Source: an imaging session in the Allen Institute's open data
# Brief, shared bursts interrupt the visual signal in layer 2/3 of a resting mouse

Hundreds of times in an hour, this whole piece of visual cortex lit up within about 60 milliseconds and then faded. These bursts came when the mouse was still and its pupil narrow. A flash on the screen could set one off, but they also arose with nothing to look at. Few cell bodies fired strongly in them. And while a burst passed, the cells' response to a film fell by half.

The mouse hardly ran, so the session shows in detail what lies within the state usually labelled "stationary". The same circuit moves back and forth between two ways of working. In one, a few selective cells fire hard at the things they prefer. In the other, that selective firing is repeatedly interrupted by brief, shared surges.

## The circuit and the experiment

Layer 2/3 of primary visual cortex receives visual signals from layer 4 and the thalamus and sends its output to deeper layers and other cortical areas. Its excitatory cells fire sparsely. They sit in a dense felt of axons and dendrites, the neuropil, which belongs both to them and to cells elsewhere.

In this 21-week-old male mouse, excitatory neurons made the calcium indicator GCaMP6s, which brightens with activity. A two-photon microscope scanned six planes between 146 and 226 µm deep, each about six times a second. After removal of likely double sightings in neighbouring planes, 1,691 cells remained. Because the planes were visited in turn, the neuropil signal they share could be followed about 37 times a second.

The head-fixed mouse had no task. It watched drifting gratings, either filling the screen or confined to a patch, along with flashed spots, photographs flashed in fixed orders, a two-minute film and five minutes of blank screen. Its wheel turned faster than 1 cm/s for only 68 seconds in the hour.

The cells were ordinary visual neurons. Some 42% distinguished among full-screen gratings, 36% among grating patches and 26% among 118 photographs, and 18% had a receptive field that spots could map. Chance would give about 1% in each case. Together the cells identified which of 24 full-screen gratings was showing on 83% of held-out trials. Every measurement below comes from this one session.

## The whole volume bursts, in trains of about one per second

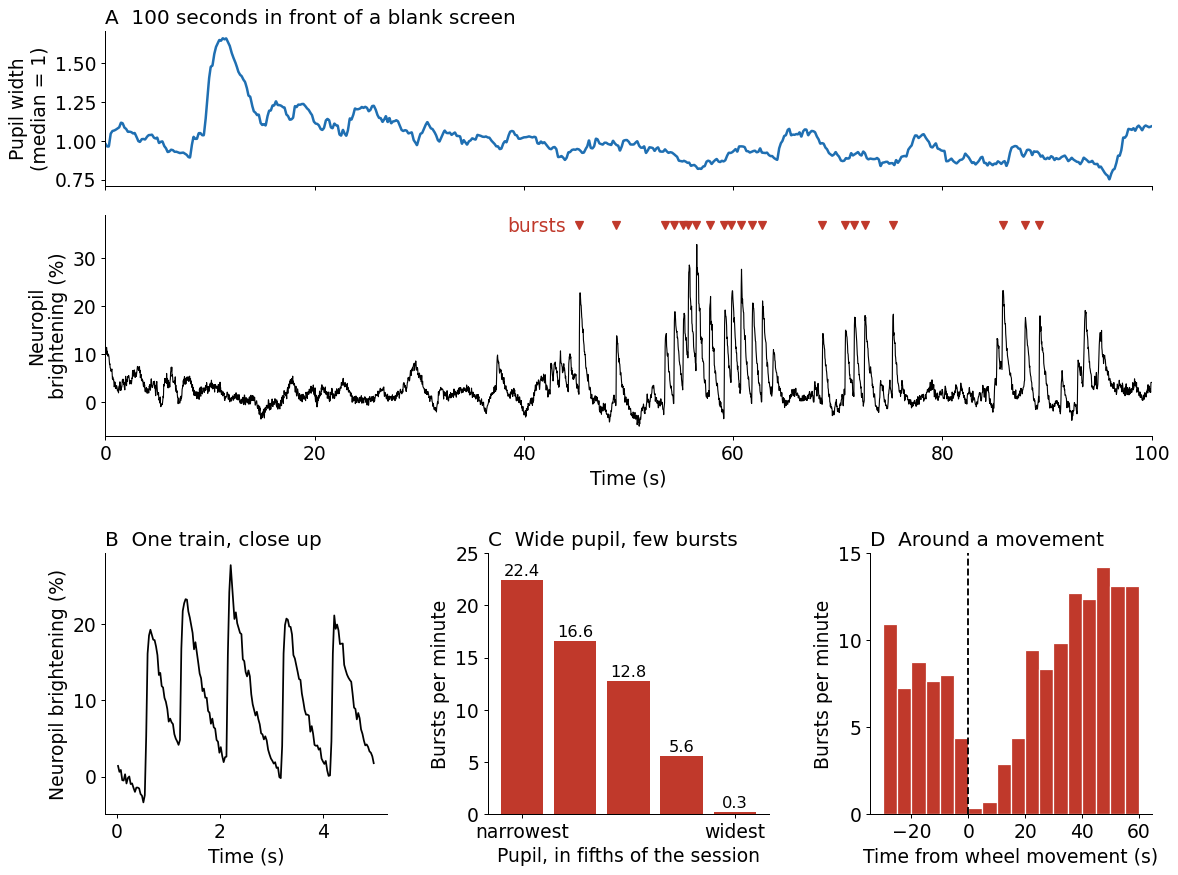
The neuropil produced 669 bursts, or 11.5 per minute, counting any brightening of at least 12% within about a tenth of a second. The typical burst was a jump of 19% and the largest reached 50%. It rose in about 60 ms and fell halfway back in a third of a second. Since the indicator itself takes time to respond, the underlying activity was probably briefer still.

Bursts were nearly equal in size at all six depths, and 99% appeared in all four quarters of the field. They tended to come in trains (panels A and B). Of the intervals between them, 56% were shorter than two seconds, against 41% expected for random timing at the same pupil sizes, and these short intervals centred on one second. The spacing was the same in front of the blank screen, so the stimulus did not supply the rhythm.

Movement of the brain is an unlikely cause. No burst occurred while the wheel was moving, and sudden dimmings of the same size happened only six times. Nor did the tissue deteriorate into bursting: the two halves of the session held 325 and 344.

From other work, the cortex of quiet, awake rodents is known to show large, slow, shared swings in membrane potential, generated largely by connections within cortex (reviewed by Poulet and Crochet, 2019). The bursts are probably the calcium trace of something similar. Excitation would spread through recurrent connections, be cut short by inhibition, and need about a second to recover.

## Bursts stop when the mouse is aroused

In the fifth of the session with the narrowest pupil, the circuit burst 22.4 times a minute. In the fifth with the widest it burst 0.3 times a minute (panel C). That is three bursts in nearly twelve minutes. Sliding the pupil record to random times never gave fewer than 94.

A long quiet followed movement. The mouse moved the wheel on 33 occasions, typically for about four seconds, and on average its pupil widened by about a third. Bursting, already declining beforehand, fell to 0.5 per minute in the ten seconds after a movement began, was still only 3.6 per minute in the next ten, and took about half a minute to recover (panel D).

Bursts also marked a turning point. On average the pupil narrowed for tens of seconds beforehand, reached its minimum at the burst, and widened by 4% over the next three seconds. This does not show that bursts rouse the animal, because a rise in arousal that ended a train would give the same pattern.

Other work has shown that quick dilations track noradrenaline fibres in cortex and long ones track acetylcholine fibres (Reimer and colleagues, 2016). In the whisker cortex, acetylcholine suppresses the slow shared swings (Poulet and Crochet, 2019). Lingering neuromodulation is therefore the likely reason that bursts stay scarce for ten to twenty seconds after a fidget, although neither transmitter was measured here.

## A flash can decide when a burst happens

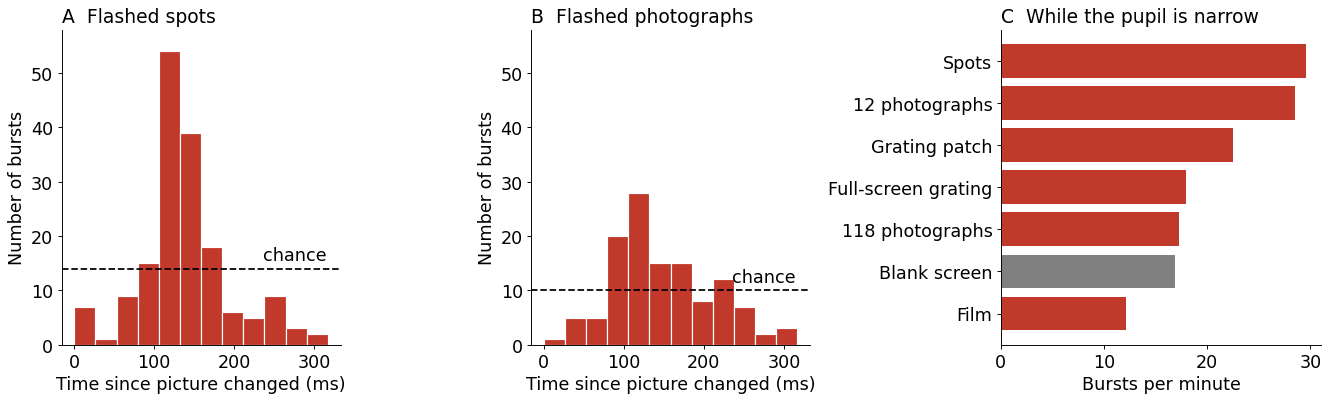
Spots and photographs changed about three times a second, and bursts locked to the changes (panels A and B). During spots, 74% of 168 bursts came 80 to 180 ms after a change, where chance would put 32%. During photographs the figure was 63% of 121. The median delay was about 130 ms for both, close to the 100 to 120 ms at which the neuropil's ordinary response to a grating rose fastest.

Yet most flashes set off nothing. A new set of spots was followed by a burst 13% of the time when the pupil was narrower than its median, and 1% of the time when it was at its widest. It mattered little whether a spot fell on the part of the screen these cells watch: bursts followed 9.9% of such flashes and 7.9% of the others, a difference within chance. Just 17 of 370 grating onsets were promptly followed by a burst, but most onsets came with a wider pupil; with a narrow one the share was 8%.

With the pupil narrow, the circuit burst 17 times a minute on the blank screen, 30 during spots and 29 during twelve much-repeated photographs (panel C). The 118 photographs timed the bursts without adding to them, and the continuous film brought only 12 a minute.

The circuit thus seems to supply the readiness, and the flash mainly the moment. The indifference to spot position suggests that a burst can start elsewhere and spread into this volume, or can arrive through a widely branching input. That is a guess, since the imaged field is too small to show where bursts begin.

## Cell bodies take only a small part

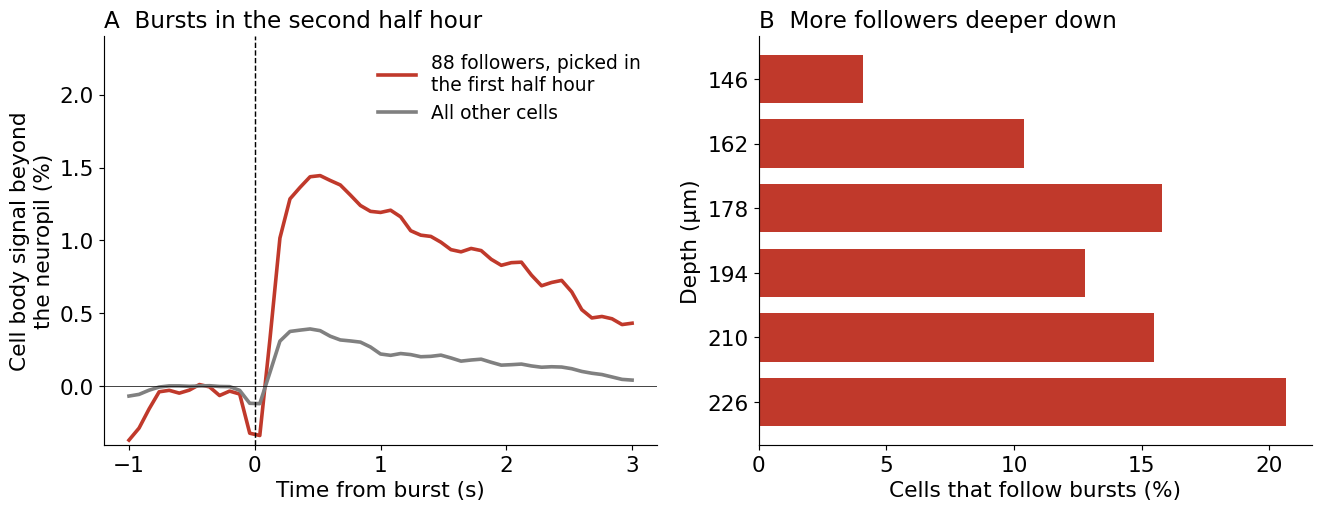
A burst looks as if every neuron had fired, but most of that light probably comes from the neuropil, which also spills into the image of each cell. The two can be partly separated because calcium in a cell body lasts longer. By a conservative test, 230 cells (14%) reliably followed bursts with a slow signal of their own. A looser test, or slightly less neuropil subtraction, raises the share to a quarter or a third.

Following was a lasting trait. The 88 cells picked out from the first half hour alone followed bursts again in the second, with a signal four times that of the other cells (panel A). Cells picked out during visual stimulation also followed the bursts that arose on the blank screen. Followers were commoner deeper down, rising unevenly from 4% of cells at 146 µm to 21% at 226 µm, although recording noise was the same at all depths (panel B).

Even the followers did little. Their extra brightening averaged about 1.5% per burst, whereas a tuned cell typically brightened by about 13% to its best grating. Large responses, meaning rises of at least 45% in half a second that probably reflect a volley of spikes, actually became rarer. About 1.8 cells in the whole volume gave one just after a burst, compared with 3.2 at nearby times without a burst. The drop remained when less neuropil was subtracted.

A probable explanation is that a burst brings excitation and inhibition together, so that many cells fire one spike or none and hardly any can sustain a volley. Single spikes are below what this recording resolves, so participation could be much wider than 14%. The depth gradient would fit a drive that rises from the lower layers, but it comes from one column of tissue.

## The response to the film halves during a burst

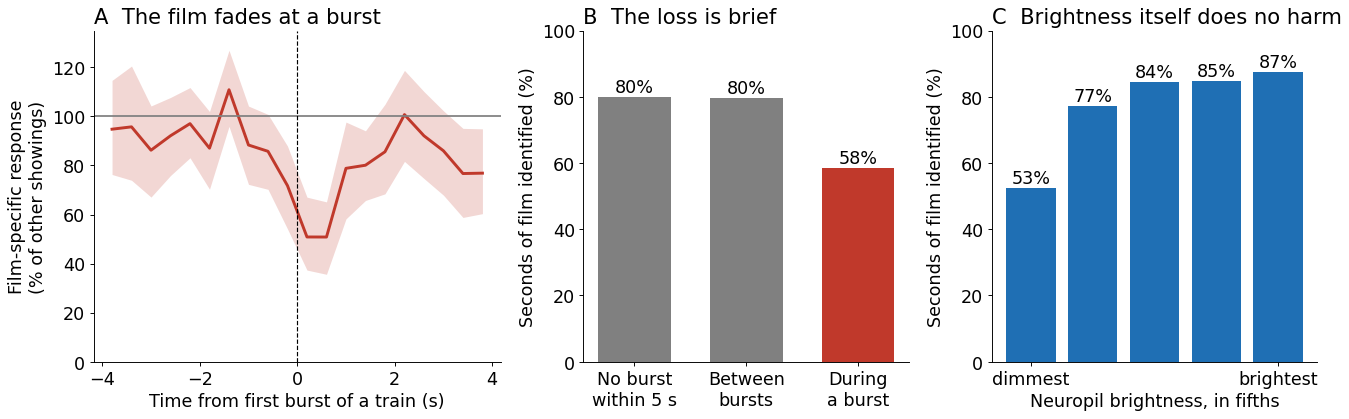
Each moment of the film evoked its own pattern of active cells, which recurred over about eight showings. The strength of that pattern on one showing can be compared with its strength on the others. At a burst it fell to 50% (95% interval 41 to 61%, for 52 bursts with no other in the preceding three seconds), and it had largely returned two seconds later (panel A). This measure excludes the shared brightening, so the film's pattern was itself weaker, and not merely hidden. A narrow pupil alone does not explain this, because burst-free moments with the same pupil size had 103% of the usual strength. The eyelids did not close, and the eye moved less than usual.

The loss had a cost. The population identified the current moment of the film, to within a second, 80% of the time when no burst was near, equally often between bursts, and 58% of the time during one (panel B). Identification of the 118 photographs fell from 42% to 21% when a burst came close to the picture, and that of grating patches from 71% to 53%. Full-screen gratings were an exception, at 83% with or without a burst. The fall for the twelve much-repeated photographs was small and uncertain.

Brightness as such was not the trouble. Identification rose from 53% in the fifth of the film when the neuropil was dimmest to 87% when it was brightest (panel C), probably because scenes that drive many cells also light up their axons and dendrites.

A smaller sag may precede the burst. The pattern stood at 79% in the last second beforehand, against 95% in the three seconds before that, but this difference is barely beyond chance and identification was still normal. If the sag is real, one guess is that visual drive lapses briefly, perhaps in the thalamus, and that the burst is a rebound. Inhibition recruited by the burst itself could account for the main loss.

## Strong, selective firing rises around movements

Large responses in single cells were rare overall, about one per cell every five minutes. With the pupil at its widest they were 1.8 times as frequent during the film as with a narrow pupil, and 1.6 times as frequent during spots. The film's own pattern grew from 96% to 122% of its usual strength between the narrowest and widest pupils, with bursts left out.

Much of this gain belonged to the moments when the mouse stirred. Within two seconds of a wheel movement, large responses were 2.6 times as frequent during the film as with a narrow pupil, and about twice as frequent during spots and grating patches. The film's pattern reached 140%, which mere shaking of the image would not produce. With movements and bursts both left out, a wide pupil brought no gain during spots or patches, and 1.4 times as many large responses to the same scenes of the film.

This was not a general rise in firing. The widest pupil brought no more large responses during full-screen gratings (1.0 times) or in its half minute on the blank screen (0.7 times). Cells also differed. The more a cell followed bursts, the less its activity rose with the pupil, even in burst-free periods (rank correlation about −0.3). There was too little running to measure its effect on tuning.

A wide pupil therefore marks the loss of the shared drive, whereas visual responses grow most with movement, or with the peak of arousal that accompanies it. Relief from inhibition is a plausible mechanism for that growth, but inhibitory cells were not visible in this mouse.

## A patch and a full screen recruit different cells

Large stimuli suppress most neurons in mouse visual cortex (Ayaz and colleagues, 2013), an effect attributed in part to somatostatin-expressing inhibitory cells (Adesnik and colleagues, 2012). One might expect the full screen to drive this population much less than the patch. It did not, although the pupil was wider during patches. Among tuned cells, the best response on held-out trials was typically 13% for the full screen and 12% for the patch.

What changed was which cells responded. Of 251 strongly driven cells, 42% responded at least twice as much to the patch, and 38% at least twice as much to the full screen. The population's response pattern to full-screen gratings repeated well after more than 40 minutes (correlation 0.83), as did its pattern for patches after about 35 minutes (0.66). Between patch and full screen the correlation was only about 0.2, even in consecutive blocks, so drift is not the reason. Among the 344 cells tuned to both, 76% kept their preferred orientation to within 30 degrees.

The cells also responded in a repeatable order. Strong responders reached half their peak between 0.25 and 0.8 seconds after a full-screen grating appeared (10th to 90th percentile), and early cells were early again on separate trials (rank correlation 0.62). The median was 0.45 seconds, against 0.6 for patches. Part of that spread probably reflects when a moving stripe reaches each receptive field.

Surround inhibition probably silences the patch-preferring cells when the screen is filled. Cells that prefer the full screen may escape that inhibition, or may simply have receptive fields at the edge of the patch. Placement probably matters, since patch-preferring cells rose from 30% to 51% across the imaged field, in the direction along which receptive fields shifted.

## The beginnings and ends of picture sequences

The strongest sustained neuropil signal of the hour came when photographs first appeared, after five minutes of blank screen. During the first pass through the twelve pictures the neuropil averaged 29% above baseline, compared with 6% on later passes. Thirteen bursts came in twenty seconds, while the wheel stayed still and the pupil stayed narrow. The later block of photographs began with a wider pupil and brought only two bursts in the same time. A rested, unadapted circuit at low arousal may be especially easy to ignite, though this happened only once.

Within two seconds of the end of each photograph block, the neuropil sank 3 to 4% below baseline, with an ordinary pupil, and stayed low until the next stimulus ten or more seconds later. This was lower than in any comparable stretch of the long blank period. Adaptation of the incoming pathways is a likely cause, but the cell bodies showed no clear dip of their own. The end of a single grating likewise drew little response: about a dozen cells at most convincingly brightened when it vanished.

## Are the bursts normal?

Some mouse lines engineered to make GCaMP6 have brief epilepsy-like discharges, which can appear mainly in the neuropil (Steinmetz and colleagues, 2017). That study found them mostly with a different combination of transgenes, but also in mice carrying this animal's indicator gene, and they were typically absent from visual cortex. The bursts here share their speed and their prominence in the neuropil. Their dependence on arousal and their timing by flashes fit ordinary resting activity, but do not prove it. Without an electrical recording, an exaggerated normal rhythm or an epilepsy-like discharge remains possible.

In either case, this cortex lit up in two different ways. When a scene drove it, the visual message lay in the strong firing of a few cells. When it burst, that firing usually weakened for about a second.

